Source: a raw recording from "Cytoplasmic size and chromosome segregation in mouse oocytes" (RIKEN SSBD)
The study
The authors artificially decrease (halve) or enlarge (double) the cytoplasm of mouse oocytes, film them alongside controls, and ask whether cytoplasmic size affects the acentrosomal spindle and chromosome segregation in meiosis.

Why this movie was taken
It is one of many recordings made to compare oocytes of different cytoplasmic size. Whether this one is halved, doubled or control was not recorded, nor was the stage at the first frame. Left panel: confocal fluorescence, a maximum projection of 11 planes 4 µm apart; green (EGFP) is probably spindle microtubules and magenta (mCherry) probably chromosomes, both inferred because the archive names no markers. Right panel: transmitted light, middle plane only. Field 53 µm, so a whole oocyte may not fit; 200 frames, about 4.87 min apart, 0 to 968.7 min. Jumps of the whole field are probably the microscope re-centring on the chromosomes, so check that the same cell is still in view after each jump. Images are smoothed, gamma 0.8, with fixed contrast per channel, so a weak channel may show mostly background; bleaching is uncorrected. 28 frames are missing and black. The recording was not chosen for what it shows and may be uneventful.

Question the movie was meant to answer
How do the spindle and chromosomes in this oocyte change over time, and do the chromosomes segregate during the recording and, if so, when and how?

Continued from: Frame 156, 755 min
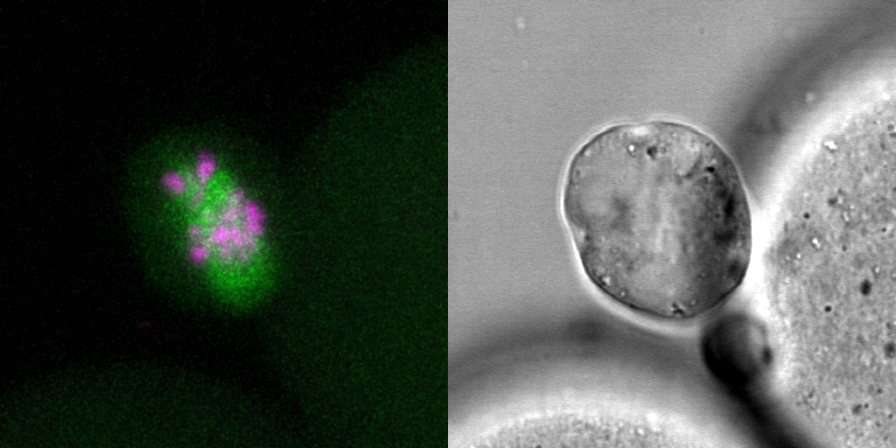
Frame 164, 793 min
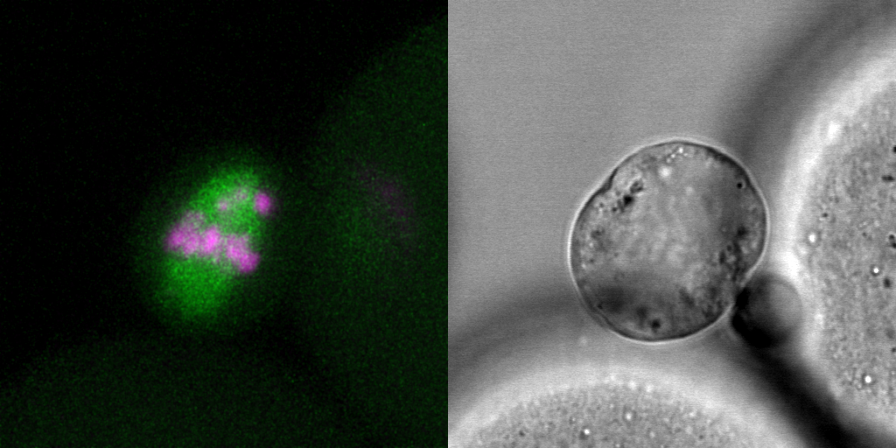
The polar body remains in a metaphase-like state with its spindle bipolar, and its stragglers begin to approach the plate. By 774 min the plate is again a tight band about 10 µm wide on a spindle about 22 µm long, with the stragglers back at about 9–10 µm. This supports tilt, not loosening or congression, as the cause of the compact view at 755 min. The stragglers resolve into about four or five bodies at 774 min, still with no matching set opposite.

From 784 to 793 min the gap falls to about 6–7 µm, roughly a third, while the spindle shortens by only about a tenth. Foreshortening alone does not easily explain that, so late congression is probably under way, perhaps as the stragglers gain attachments to the second pole. The spindle axis wavers and turns roughly 50° in all, carrying the stragglers back toward the neighbouring large cell. Shallow cortical dents shift position without becoming a furrow.

A faint chromosome band appears in that cell at 793 min. It may be the oocyte's own dyads re-entering the imaged volume, but it is too blurred to stage.

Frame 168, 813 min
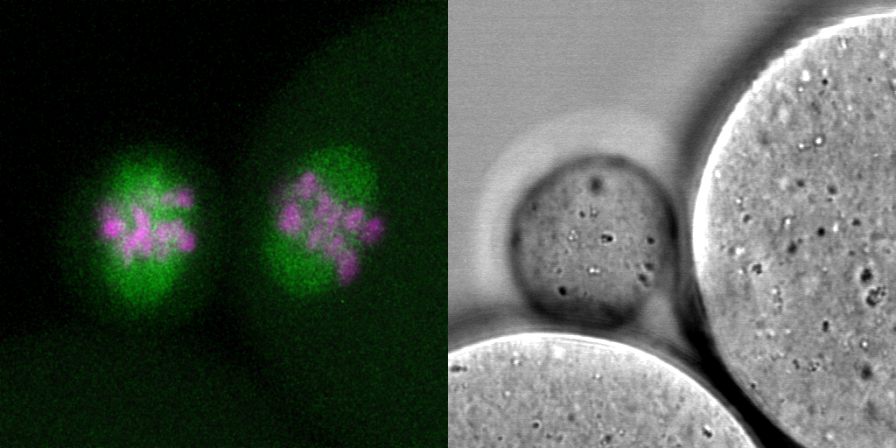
The oocyte is still holding its meiosis II chromosomes in metaphase and has not separated sister chromatids. Its spindle comes back into the imaged volume as focus moves from the polar body to the oocyte, confirming that the faint band at 793 min was its dyads. By 813 min a loose belt about 13–15 µm across lies between two microtubule-rich halves, with no second set. Cytostatic factor is probably restraining APC/C, as in other unfertilised mouse oocytes. The spindle, about 19 µm long, lies a few micrometres beneath the cortex facing the polar body, more nearly parallel than perpendicular to it, so there is no sign of inward migration.

In the polar body, the stragglers draw steadily closer to the plate, from about 6–7 to 4 µm, while the spindle shortens only slightly, from about 20 to 18–19 µm. The fall is far larger than the change in length, so late congression is the likelier explanation, though tilt produced a similar view at 755 min and may contribute.

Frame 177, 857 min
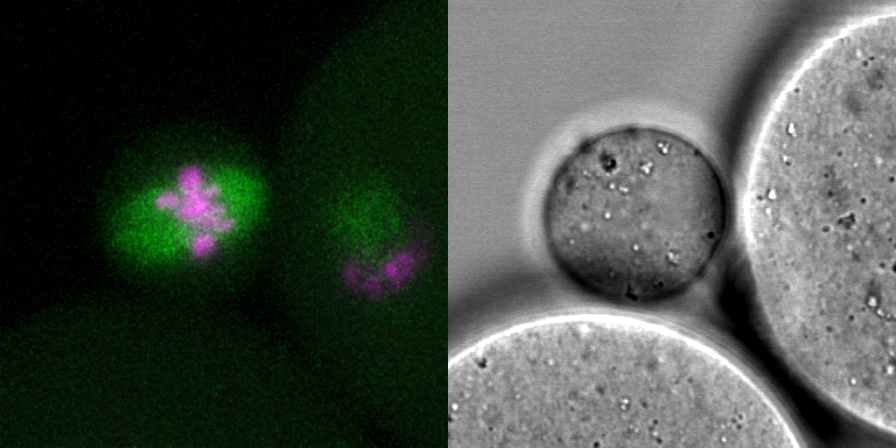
The oocyte remains in metaphase II, with its presumed dyads now on an orderly plate and its sister chromatids unseparated. From 813 to 837 min, the loose belt straightens to about 14 µm across and 6 µm thick, midway along a 20 µm spindle. A more side-on view may contribute. By 842 min the belt has turned about 70°, roughly twice as far as the spindle axis, and lies obliquely, but it stays single, as expected if cytostatic factor still restrains APC/C. Its dimming at 857 min reflects the imaged volume returning to the polar body, not spindle loss.

The polar body has probably corrected its alignment error: at 828–842 min its spindle is about 19 µm long in view, no shorter than at 813 min, yet no group remains near a pole. After their steady approach, the stragglers have probably congressed, perhaps after gaining attachments to both poles. The spindle is also shorter than the 22–24 µm it spanned while chromosomes sat at its pole. The plate remains ragged, but no furrow or segregation is visible. This spindle turns the opposite way to the oocyte's, so the two cells may be rolling against each other.

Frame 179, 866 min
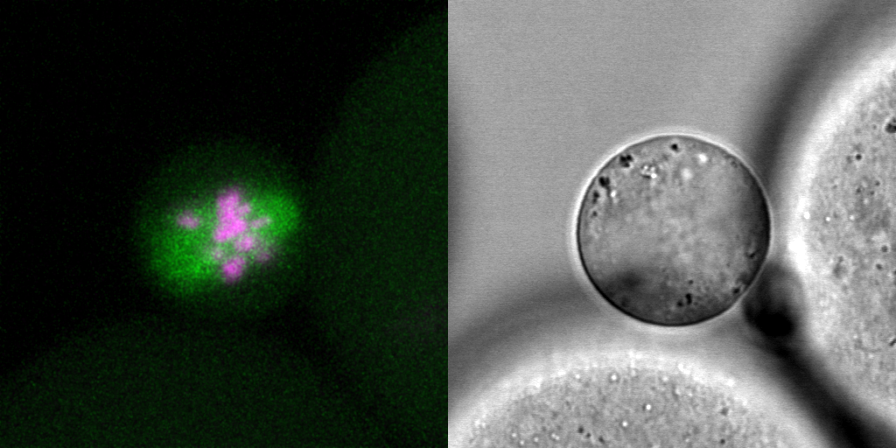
The polar body's metaphase-like alignment is unstable: a small chromosome body is drifting from the plate toward the pole farther from the oocyte. At 857 min it still touches the plate's edge, at 862 min a gap opens, and by 866 min it lies about 5 µm away and stands alone. The spindle stays about 20 µm long with little change of axis, so tilt alone does not easily explain the gap. One sister kinetochore has probably lost its attachment, letting the other pull the body poleward, though cohesion failure could do the same. Other bodies fray on the opposite side, but no matching sets form and the cortex stays round without a furrow, so this is not an organised anaphase. My view at 857 min that the alignment error was corrected now looks too strong; this may be a former straggler or a new one.

The oocyte's dyads fade out because the imaged volume is moving onto the polar body, so their state cannot be judged.

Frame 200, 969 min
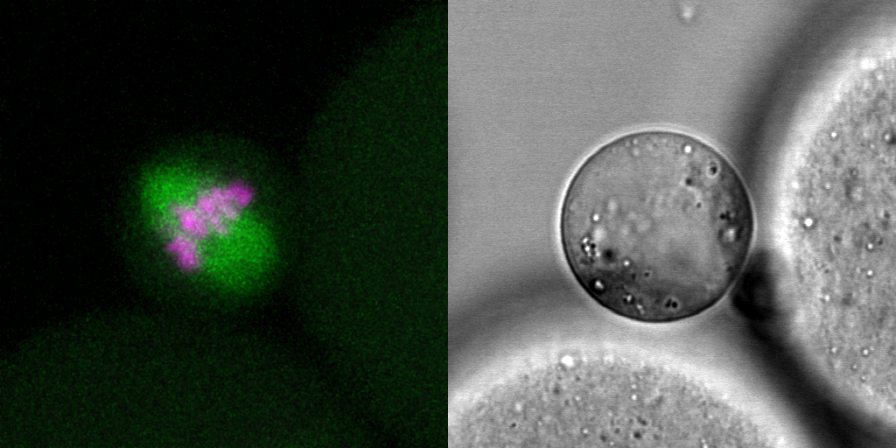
The polar body recovers its metaphase alignment and holds it to the end of the recording. By 886 min the lone body is no longer apart, and the chromosomes form one ragged band about 12 µm across on a bipolar spindle 18–20 µm long. Because the spindle is seen nearly side-on, the stray body probably re-attached to both poles and congressed, although overlap could hide it. Small bodies still fray from the band at 935 min, but none settles at a pole.

The spindle axis turns about 110°, with some reversal around 915 min, while granules shift the same way around the cortex, so the cell is probably still rolling.

No matching sets or furrow are visible more than four hours after this plate first formed. Inherited cytostatic factor probably restrains APC/C, though checkpoint signalling from poorly attached chromosomes could contribute. The oocyte's dyads remain out of view, last seen unseparated. The only segregation seen is anaphase I, which began between 511 and 516 min.

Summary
A mouse oocyte must halve its chromosomes with a spindle built without centrioles. This oocyte begins in prophase I with an intact germinal vesicle, which breaks down between 15 and 24 min. Presumed microtubules gather among the condensed chromosomes by about 49 min and form a ball, over which separate bivalents spread. The spindle is first visibly bipolar at 273–277 min, with a belt of chromosomes. The belt then disappears and returns, notably at 380–389 min, probably in part because the spindle turns, and a plate is established from 419 min. The spindle meanwhile shifts from about 9 to 2–3 µm beneath the cortex in projection. Anaphase I begins between 511 and 516 min. The spindle then swings perpendicular to the cortex, delivering one homologue set into a polar body as the furrow narrows around the midzone. The midbody bundle is undetectable by 604 min, and by 638 min both cells have new spindles. The oocyte aligns its presumed dyads and remains in metaphase II when last clearly seen, around 842–857 min. The polar body also reaches a metaphase-like state, repeatedly leaves chromosomes off the plate, and ends aligned at 969 min, without visible segregation.

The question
The movie answers this clearly for meiosis I. Homologues segregate once, starting between 511 and 516 min, roughly eight hours after nuclear breakdown. The single mass at 511 min, the two sets 11 µm apart at 516 min and 17 µm apart at 521 min, and their delivery to polar body and oocyte at 535–545 min show it, with no lasting laggard in projection. Individual chromosomes cannot be counted, so correct segregation is unproven.

For meiosis II the answer is partial. The oocyte's sister chromatids are unseparated when last clearly seen, but it leaves the imaged volume before the end. One recording of unrecorded treatment cannot show whether cytoplasmic size matters. Its diameter of about 60 µm lies between two other recordings of the set, about 52–58 µm, and a third near 80 µm, so size alone does not assign it to halved or control.

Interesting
1. The polar body and oocyte build spindles of similar length, about 19–24 and 19–20 µm, although the polar body is only about 22 µm wide. Spindle length may not follow cell volume simply here; in two-cell mouse embryos the ratio of nuclear to cytoplasmic volume matters [PMC4757572]. The polar body may also inherit disproportionate material. Confidence is moderate because tilt alters length. Three-dimensional measurements with tubulin quantification across sizes would test this.

2. The polar body's chromosomes stray from the plate, and its first stragglers rejoin over about 40 min, yet it remains metaphase-like for over four hours. Cytostatic factor, checkpoint signalling or both could hold it. The lack of segregation is fairly certain, its cause unknown. Securin or cyclin B reporters, Mad2 imaging, and Mps1 or Emi2 inhibition could separate these.

3. The polar body is large although the spindle already lies near the cortex, oblique to it, when anaphase starts, and it turns perpendicular only afterwards. A spindle long relative to the cell may leave its midzone deep, as proposed for large polar bodies in Mos-depleted oocytes [PMC6168559], and late turning may add to this. The sequence is fairly certain, though depth is measured in projection; causality is speculative. Actin imaging and acute formin-2, Arp2/3 or myosin inhibition would test it.

